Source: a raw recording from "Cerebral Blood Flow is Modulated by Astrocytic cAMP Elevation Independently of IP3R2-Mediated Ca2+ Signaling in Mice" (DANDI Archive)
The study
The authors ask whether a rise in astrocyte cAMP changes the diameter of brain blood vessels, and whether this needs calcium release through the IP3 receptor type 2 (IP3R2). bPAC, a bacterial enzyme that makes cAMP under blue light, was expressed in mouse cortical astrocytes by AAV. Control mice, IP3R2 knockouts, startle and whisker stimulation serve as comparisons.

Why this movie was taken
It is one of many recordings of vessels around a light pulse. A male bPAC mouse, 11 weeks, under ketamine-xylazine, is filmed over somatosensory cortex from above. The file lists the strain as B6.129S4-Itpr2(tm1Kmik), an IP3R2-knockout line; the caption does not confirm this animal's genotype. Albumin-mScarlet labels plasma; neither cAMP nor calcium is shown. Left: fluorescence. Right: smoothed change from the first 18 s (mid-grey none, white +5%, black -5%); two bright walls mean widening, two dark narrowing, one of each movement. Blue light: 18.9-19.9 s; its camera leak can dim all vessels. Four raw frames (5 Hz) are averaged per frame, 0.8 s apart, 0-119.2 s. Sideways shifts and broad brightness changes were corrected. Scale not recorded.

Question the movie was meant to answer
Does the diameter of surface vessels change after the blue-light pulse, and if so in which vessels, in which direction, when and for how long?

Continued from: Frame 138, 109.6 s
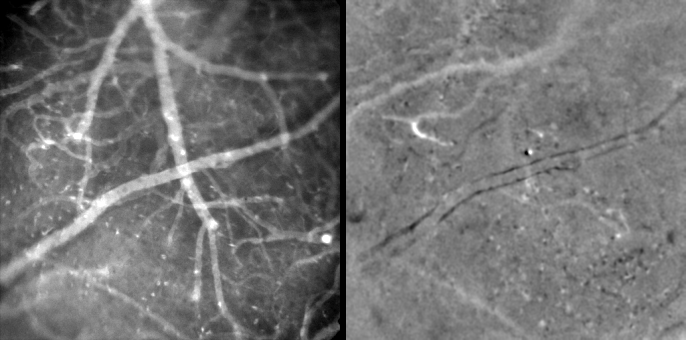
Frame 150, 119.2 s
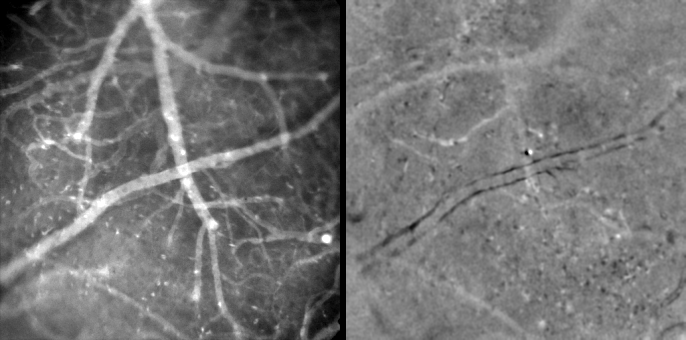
The oblique, probably arterial vessel ends the recording still narrowed, about 99 s after the pulse, with no return to resting calibre. Its paired dark margins hold throughout and its width is 5-6% below rest, so a narrowing that passed its resting range at about 73 s has lasted some 45 s, eased only once near 99 s. The tree's trunk shows no paired walls; its lower part is 1.5-2.5% narrower by a gradual drift, and a faint, full-width brightening along it suggests plasma content, an underlying vessel or slow focus change, not dilation.

The small network now stays mostly plasma-rich. Plasma fills the loop's lower segment at 111.2 s, clears by 112.8 s, re-enters at 114.4 s and drains through the connecting vessel by 119.2 s, without the strong red-cell phases seen earlier. The long collecting vessel's plasma slug peaks near 111.2 s and fades.

Overall, the oblique vessel dipped near 29 s, widened from about 34 to 60 s, then narrowed, while the tree scarcely changed. Selective change in the vessel that looks arterial fits altered smooth-muscle tone. One recording cannot tell a delayed cAMP effect from spontaneous vasomotion or from light itself, nor test IP3R2.

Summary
Pial arteries feed the cortical capillary bed and veins drain it; arterial smooth muscle normally sets calibre. Albumin-mScarlet marks plasma, so narrow vessels brighten or darken as plasma and red cells exchange. A branching tree and a smooth oblique vessel crossing it dominate the field. The oblique vessel is probably an artery: it is even and sparsely branched, seems to cross over the tree, and shows spontaneous 1% swings, as mouse arterioles do while venules hardly change (PMC12096159). The tree is then probably venous. Plasma alone cannot prove this. The tree shows no paired-wall change; its full-width dimming at 19.2 s is light leak.

The oblique vessel swings about 1% before light (down near 12 s, up near 16 s). It dips 2.5% near 29 s, widens 2-3% from about 34 to 60 s, and narrows from about 73 s, reaching 5% near 88 s, easing near 99 s and ending 5-6% below rest.

Between the tree's branches, a fine network of uncertain depth alternates between plasma-rich and red-cell-rich flow, before and after light, and is mostly plasma-rich after 95 s. A larger vessel carries occasional plasma slugs toward the top of the tree, suggesting drainage.

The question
Yes for one vessel; the cause is not shown. The oblique vessel widens from about 14 s after the pulse ended (34.4 s), peaks at 3% near 38 s and returns by about 61 s. It is then narrower than rest from about 73 s to the end. The tree's upper trunk stays within about 0.5%; its lower trunk and left branch drift down 1-2.5% late, without paired walls, so slight focus drift may contribute. In another recording of this mouse with a 0.2 s pulse, the same vessel dips 1.4% near 26 s, widens 2.3% near 34 s for about 5 s, then ends about 3% narrower. Large vessels in a control recording stay within about 0.5%, though their types are unknown. The repeat favours a light-linked sequence, shorter after less light, but two trials could still catch similar vasomotion. Blue light alone can dilate surface arterioles and not veins in mice without opsins (PMC5290324), so cAMP is not isolated. Genotype is unconfirmed, so IP3R2 is not tested.

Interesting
1. The loop's inlet and the second branch carry opposite contents almost throughout (clear at 16.0, 60.0, 80.8, 99.2 s). Upstream branching may split red cells unevenly. The opposition is sure, the mechanism less so. Labelled red cells and fast line scans through both feeders would test it.

2. A red-cell-rich stretch pauses in the loop at 81.6-83.2 s while plasma fills the other limb, suggesting a brief stall that diverts flow. I am moderately unsure, given 0.8 s sampling. Faster two-photon imaging with labelled red cells, leukocytes and pericytes could identify the obstruction.

3. The oblique vessel's changes are uneven: a short stretch at a side branch is 5-8% wider at 22-26 s, before the vessel as a whole dips and then widens. This could be local wall relaxation or plasma filling the branch mouth. A smooth-muscle calcium sensor, flow direction, no-bPAC light controls and long no-light recordings with depth control would separate these.

